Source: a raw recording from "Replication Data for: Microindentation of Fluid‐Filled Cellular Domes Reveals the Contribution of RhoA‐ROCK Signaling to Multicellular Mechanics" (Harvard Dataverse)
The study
The authors indent fluid-filled domes, places where a cultured cell monolayer lifts off the dish, with a micro-tensiometer to study RhoA-ROCK signalling in multicellular mechanics. This movie is not an indentation; it belongs to a confocal permeability assay with 4 kDa dextran.

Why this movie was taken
Nine fields were each recorded twice at '0hr' and twice at '2hr' of Rho activator (Rho Activator II, inferred from a folder name; dose unknown), with no untreated time-matched control. This is field 3, third of its four recordings, begun 160 min after the first baseline began. Live monolayer, top view; cell type and species are not stated (iPSC-derived choroid-plexus-like epithelium is inferred from a lab sheet). Grey is 488 nm-excited fluorescence, inferred to be the dextran; darker areas then hold less dye in the optical section. There is no recorded cell label, domes are not annotated, and the bright specks are unidentified. One confocal plane, 4x, 3.04 µm/pixel, field 3.1 mm wide; 7 frames, 86 s apart, 0 to 518 s. Dextran and drug addition times are not recorded; no stimulus is recorded during the movie. Contrast is fixed within the movie, with the brightest specks clipped, so brightness cannot be compared between movies.

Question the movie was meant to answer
How is the dye distributed across the monolayer at nominal 2 h of Rho activator, and does this change over about 9 min?

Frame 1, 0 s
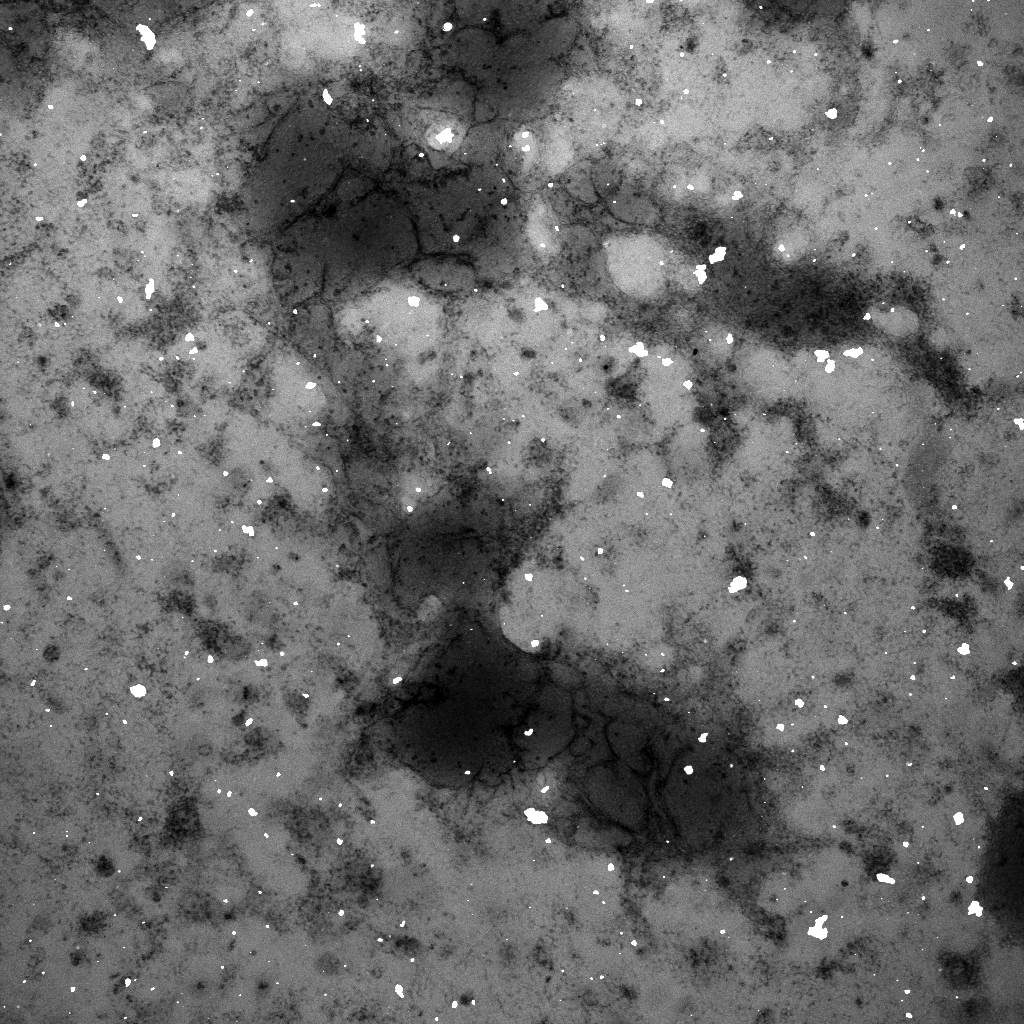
This epithelial monolayer, probably choroid-plexus-like, is a sheet sealed by tight junctions. In dome-forming cultures such as kidney MDCK cells, ions pumped across the basal side draw water after them, and where the sheet detaches from the dish the trapped fluid lifts it into a dome. Native choroid plexus carries its Na+ pumps apically and secretes the other way (PMC5508927), so domes in such a culture would imply altered polarity or net basal transport, which nothing here reports. A 4 kDa dextran should cross mainly between cells, so dye beneath the sheet would report leaky junctions or breaks. Rho Activator II is known to lock RhoA in its active state; ROCK then raises actomyosin tension, which could strain junctions or make domes contract and empty. With no untreated control, this recording cannot assign any change to the drug.

At nominal 2 h, the dye is strongly uneven. Much of the field holds dye, while several areas hundreds of micrometres wide hold much less. The broad dim areas are probably domes, their fluid still partly shielded from dye, and the darker branching lines within them may be folds or ridges of cells that displace dye. Thick or piled-up tissue in the optical plane could look similar. Rounded, sharp-edged bright pockets beside them may be dye-filled lumens or domes that have leaked. Small granular dark patches elsewhere are probably cells or clusters that exclude dye. One plane cannot show whether dye lies above or below the sheet, so the pattern alone does not measure permeability.

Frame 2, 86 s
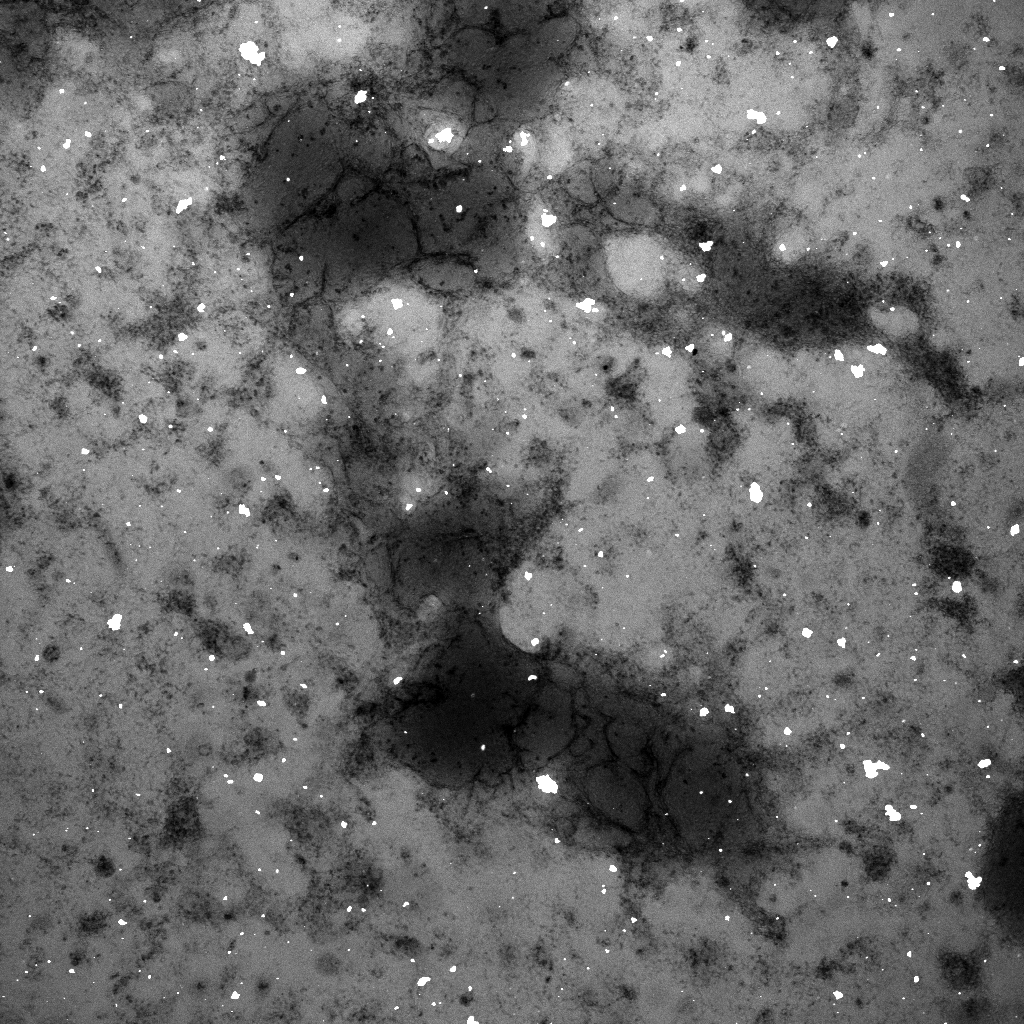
The epithelium and its dye pattern held steady over these 86 s. The broad dim areas keep their outlines and branching dark lines, and the rounded bright pockets keep their sharp edges. No dome visibly collapsed or filled, and no dye front crossed a boundary, so any leak into the dim regions is too slow to see over this interval.

The fluid does move. Most bright specks shifted by tens to perhaps hundreds of micrometres while the cells stayed put, so they are probably dye aggregates or debris carried in the medium, perhaps by convection. Individual matches across 86 s are uncertain. A few specks stayed in place, some in or beside bright pockets, and are probably stuck or trapped there.

Specks also change position across the dim areas. If they drift above the sheet, the section there probably takes in some open medium as well as tissue or dome fluid, so intermediate brightness need not mean partial leakage.

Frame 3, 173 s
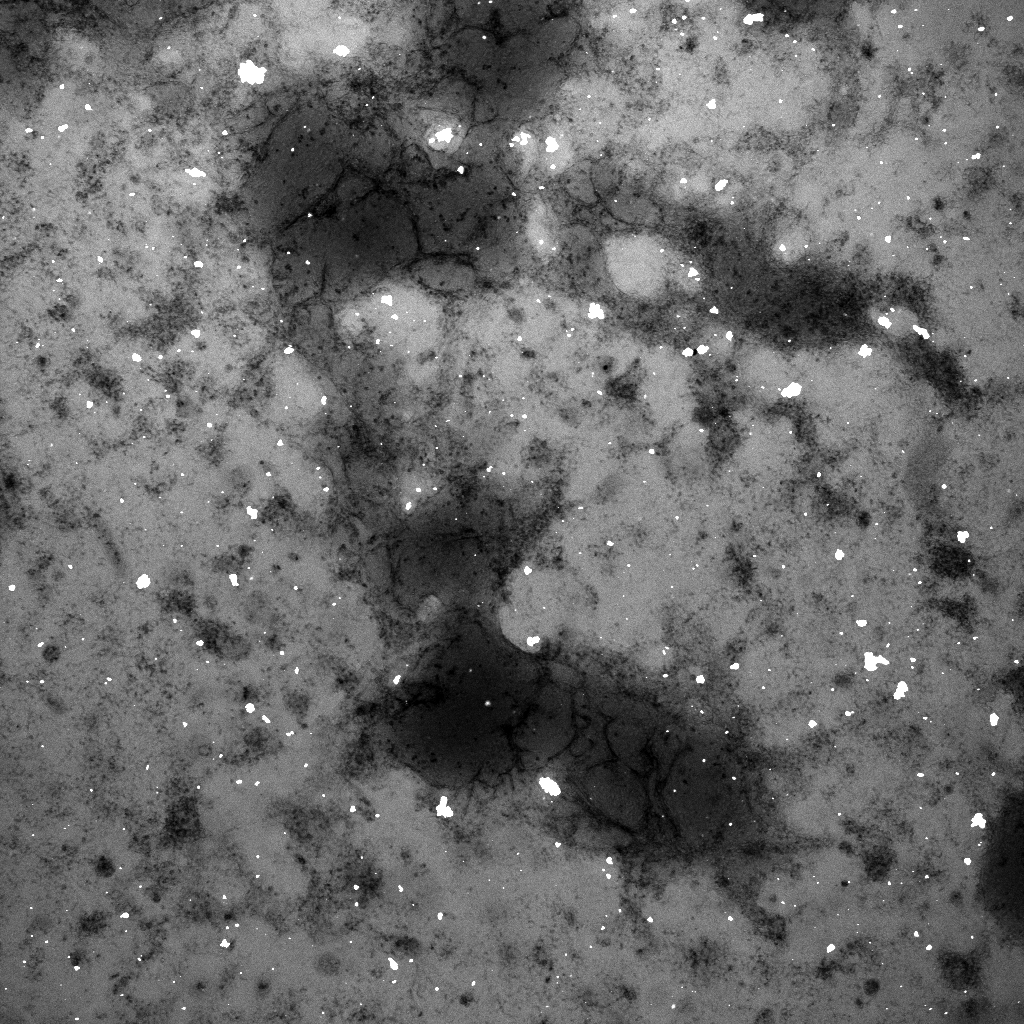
The monolayer kept its architecture: the probable domes, their branching dark ridges and the rounded bright pockets match the previous frame. If high RhoA-ROCK tension is acting here, it did not visibly collapse a dome, rearrange these folds or open a breach over 86 s. The darkest part of the large lower dim area nevertheless brightened by about 2% relative to dye-rich areas, while the adjoining dim area hardly changed. That could be slow dye entry, or a sinking roof that lets more medium into the section.

The medium above the cells is probably flowing in a partly ordered way. One large, branched aggregate kept its shape while travelling about 0.3 mm, roughly 3.7 µm/s, and many neighbours went the same way. A rounded dye-excluding body, probably a loose cell clump, moved about 0.4 mm in that direction on the opposite side of the field. That fits convective flow better than diffusion, though its cause is unrecorded.

Smaller specks over the dim areas seem to have shifted in the same direction, many by a smaller distance. This supports the earlier idea that the section there includes some open medium, with slower flow perhaps reflecting drag near the sheet. Specks in several bright pockets stayed put, consistent with adhesion or shelter from flow, but this does not show that those pockets are sealed.

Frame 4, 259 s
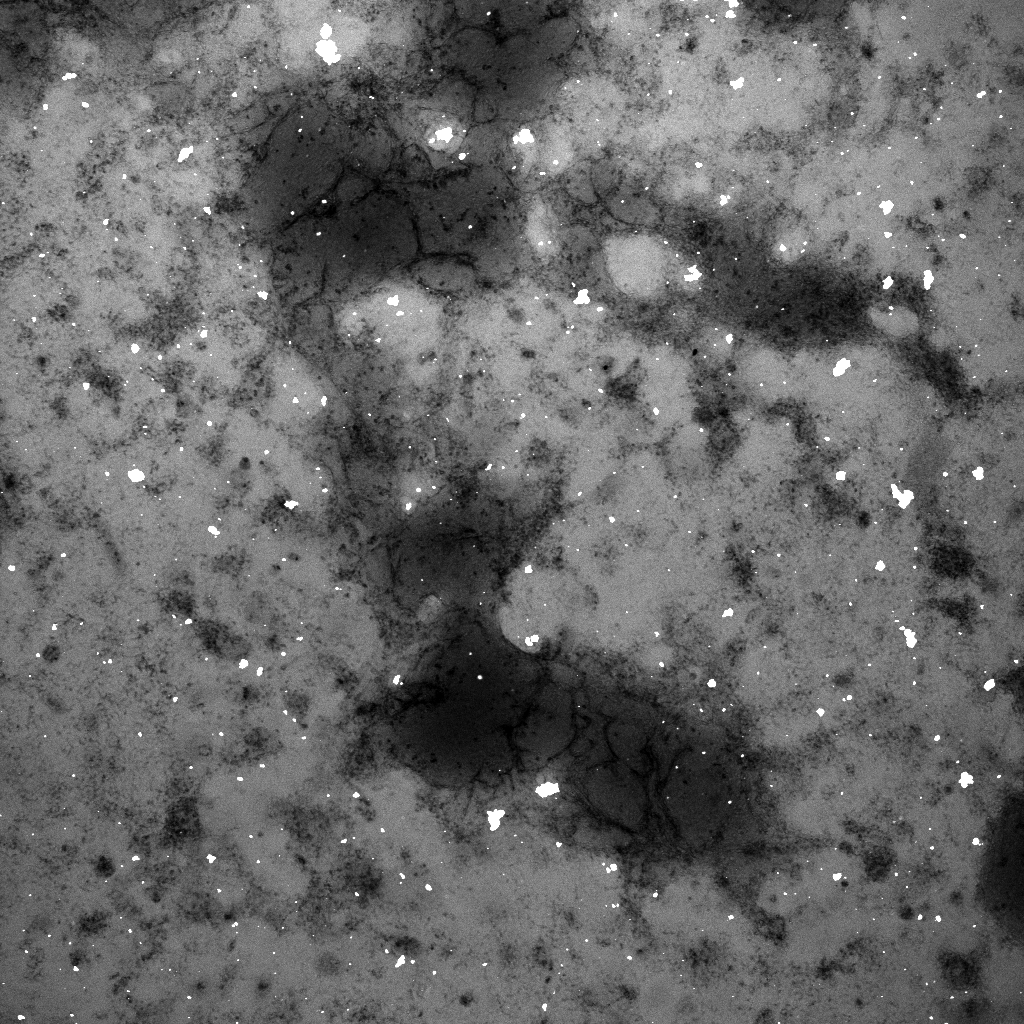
The epithelium again held its shape: the probable domes, their dark branching ridges and the sharp-edged pockets all persist, and no dome emptied. The darkest part of the large lower dim area brightened by a further 2% or so relative to dye-rich areas, while its neighbour stayed level. A local, repeated rise fits slow dye entry into one probable dome, or its roof slowly sinking. For the regions that stayed level, a steady pattern cannot tell an intact barrier from a leak that has already equilibrated.

The medium kept flowing the same general way, though not as one block. Many small specks over the dim areas shifted together by roughly 60–90 µm, whereas several large aggregates moved 0.15 mm or more. Two rounded dye-excluding bodies, probably loose cell clumps, each drifted about 0.25 mm the same way. The branched aggregate probably travelled about 0.5 mm, if its changed outline reflects turning. Different heights in the flow could explain the spread in speeds.

Two large aggregates at the small bright pocket beside the right-hand dim band are no longer there, and similar ones now lie just beyond it; they were probably drifting above it. The pocket's outline and dye did not visibly change, so their departure is not evidence of rupture. Specks that remain at other pockets are probably stuck.

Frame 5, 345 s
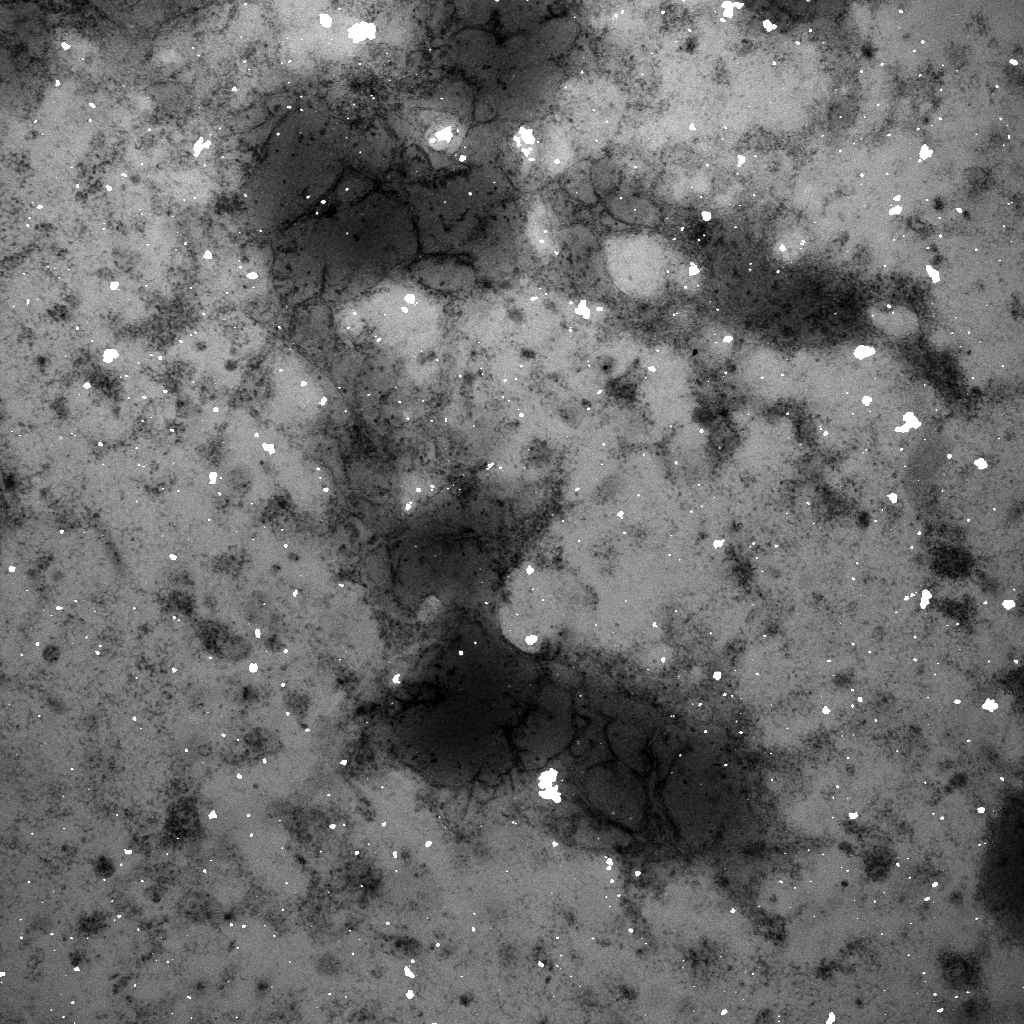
The epithelium again kept its architecture: the probable domes, their dark ridges, the sharp-edged pockets and the attached granular patches hold their places. If ROCK-driven tension is high, it is either balanced by cell adhesion and dome pressure or acting too slowly to show as collapse; these frames cannot tell which. The darkest part of the large lower dim area brightened by about 4% relative to dye-rich areas, its largest step so far, against about 1.5% in the adjoining dim area. This strengthens the case for slow dye entry or a sinking roof there, though part of the step is shared across the dim areas.

The medium still moves the same general way, but perhaps more slowly for some aggregates. The branched one probably travelled about 0.22 mm, near 2.5 µm/s, and turned as it went. Neighbouring aggregates moved from about 30 to 230 µm, while the two rounded dye-excluding bodies drifted about 0.3 and 0.4 mm. The flow therefore remains uneven, or some particles are dragging on the cells; these bodies are probably loose cell clumps rather than part of the sheet.

At the lower edge of the large lower dim area, an aggregate has become larger while a neighbour about 0.19 mm away has disappeared from its place. The neighbour probably drifted into one stuck there, though they may only overlap. Nothing about that edge indicates a leak, so this is particle capture at most.

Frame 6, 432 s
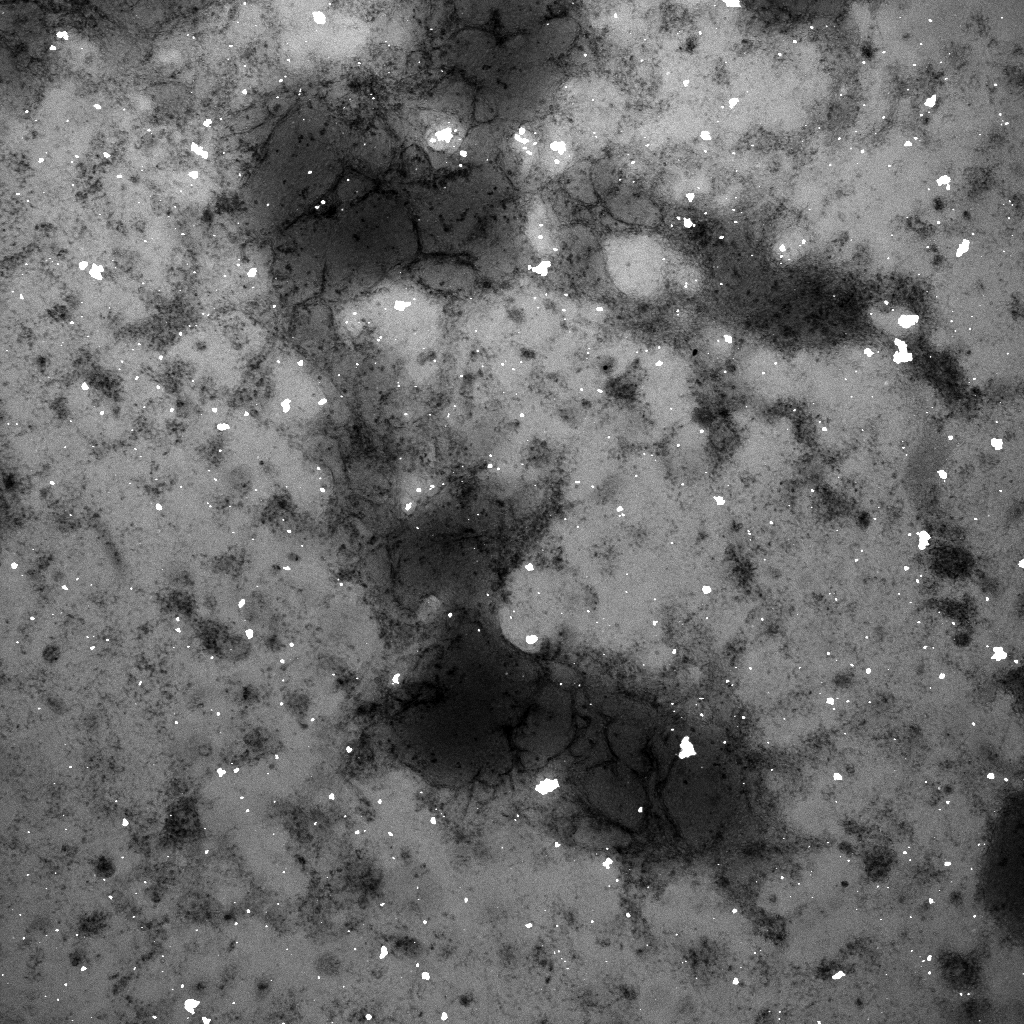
The epithelium again held its architecture: the probable domes, their dark ridges, the attached dye-excluding clusters and the sharp-edged pockets match the previous frame. If RhoA-ROCK tension is raised here, it did not empty a dome or open a breach in this interval. The darkest part of the large lower dim area gained only about 1% relative to dye-rich areas, a small step that keeps its upward trend while the adjoining dim area stayed level.

The medium kept carrying particles across the sheet, many by 0.1–0.2 mm. Two rounded dye-excluding bodies also rode along, each by about 0.4 mm, and one now lies against a granular cluster below the right-hand dim band. They are probably loose cell clumps, so that contact is an arrival, not a cell leaving the sheet. The branched aggregate probably moved another 0.22 mm, reaching the edge of the small pocket beside the right-hand dim band, while another now overlies that pocket. The pocket's outline did not visibly change, which supports particles passing above it rather than a leak.

At the lower dim area the enlarged aggregate has shrunk to its earlier size, and a large one now lies about 0.44 mm away over the dome. That displacement runs across the prevailing flow, so the large one more likely drifted in from another plane than broke free. The capture I suggested earlier was therefore temporary at most.

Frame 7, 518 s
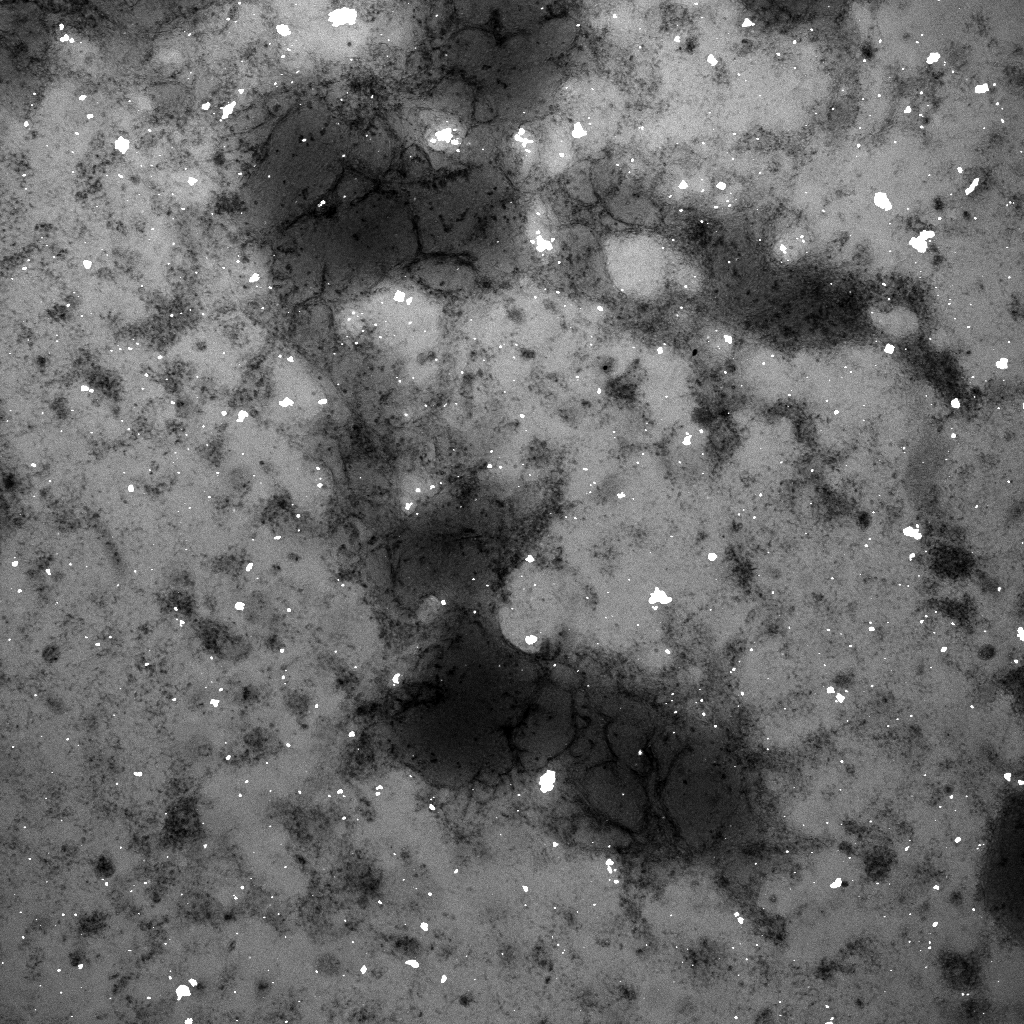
The epithelium kept its architecture to the end: over about 9 min the probable domes, their dark ridges and the sharp-edged pockets kept their outlines, and none emptied. One compartment did change. The darkest part of the large lower dim area brightened by about 3% relative to dye-rich areas in this interval and by about 14% in all, while the adjoining and upper dim areas stayed within about 1% of their starting levels. This fits slow dye entry into one probable dome, or a sinking roof bringing more medium into the section; it remains far dimmer than the dye-rich field.

The rounded, dye-excluding body about 50 µm across that lay against the granular cluster below the right-hand dim band has moved on by about 80 µm. The cluster looks the same without it, and the body had drifted there from elsewhere, so it is probably a loose cell clump carried by the medium rather than tissue shed from that edge. A second such body moved about 0.17 mm on the other side of the field.

The pocket beside that band is now clear of large aggregates with its outline intact, which supports their having passed over it. The large aggregate over the lower dome probably moved about 0.46 mm, so particles are still carried freely above that dome.

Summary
In an epithelial monolayer, tight junctions restrict dextran passing between cells, ion-driven water transport can lift domes, and RhoA-ROCK-driven actomyosin tension pulls on both. Here, at nominal 2 h of Rho activator, the sheet kept one uneven dye layout from 0 to 518 s. Broad dye-poor areas, probably domes but possibly thick or raised tissue, kept their outlines and branching dark ridges. Sharp-edged dye-rich pockets and attached dye-excluding clusters also held. No dome emptied and no breach opened, so any tension was either balanced or acting too slowly to show as collapse.

One compartment changed. The darkest part of the large lower dim area brightened steadily, by about 14% of its displayed level relative to dye-rich areas. The adjoining and upper dim areas stayed within about 1%, and the dim strip above it fell about 4%. This fits slow dye entry there or a gradual change in dome shape; elsewhere an intact barrier, a slow leak or an equilibrated one all remain possible.

The medium kept moving: aggregates and at least two rounded dye-excluding bodies travelled tens to hundreds of micrometres between frames, while other aggregates stayed stuck in pockets.

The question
Partly answered. The dye is unevenly distributed: dye-rich over most of the field, low in broad probable domes, lowest along their ridges and in the darkest lower lobe, and high in rounded pockets (0 s). That tissue-scale layout does not visibly change over about 9 min. Measured brightness is steady in most regions but rises in the darkest lower lobe, by a small amount that closes only about 3% of its gap to the dye-rich field (0 against 518 s). The movie cannot show whether dye crossed the sheet, because one plane does not separate apical from basal dye and dye addition time is unknown. Nor can it assign the pattern to Rho activator. The first baseline recording of this same field already shows the same dim areas, main ridges and pockets, so most of the layout predates nominal 2 h. The same lobe also brightened there, by roughly 8% in 9 min and less regularly, so a slow rise is not specific to the drug.

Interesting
1. One dim lobe brightens while its neighbours do not (0–518 s). It may be a dome with a slow leak, or one whose roof is sinking through the section. The rise is clear; its cause is a guess, and a purely field-wide focus or gain change would not be so local. Test with z-stacks, longer recording and an untreated time-matched control.

2. Branching ridges persist inside the dim areas. They may be folds of slack or buckled dome epithelium, or thick cell cords. In the lower dim area they look sharper and more numerous than in the first baseline recording, which could be added folding or a different focal plane. I am confident in their stability here, moderately in folding. Test with z-stacks, F-actin, ZO-1 and phospho-myosin staining, and ROCK inhibition.

3. Rounded dye-excluding bodies about 50 µm across ride the flow: one can be followed from 173 to 518 s on the right of the field, another through all frames on the left, each by up to about 0.45 mm per frame. They are probably shed cell clumps; their identity is uncertain. Some pockets also retain aggregates, notably the one beside the upper dim area, which holds one at every frame. The elongated pocket nearby gains a large one at 432–518 s, but a similar one at 86 s was gone by 173 s, so this may be passage. Test with faster imaging, nuclear and viability dyes, inert beads, and an untreated control to ask whether Rho activation increases shedding.

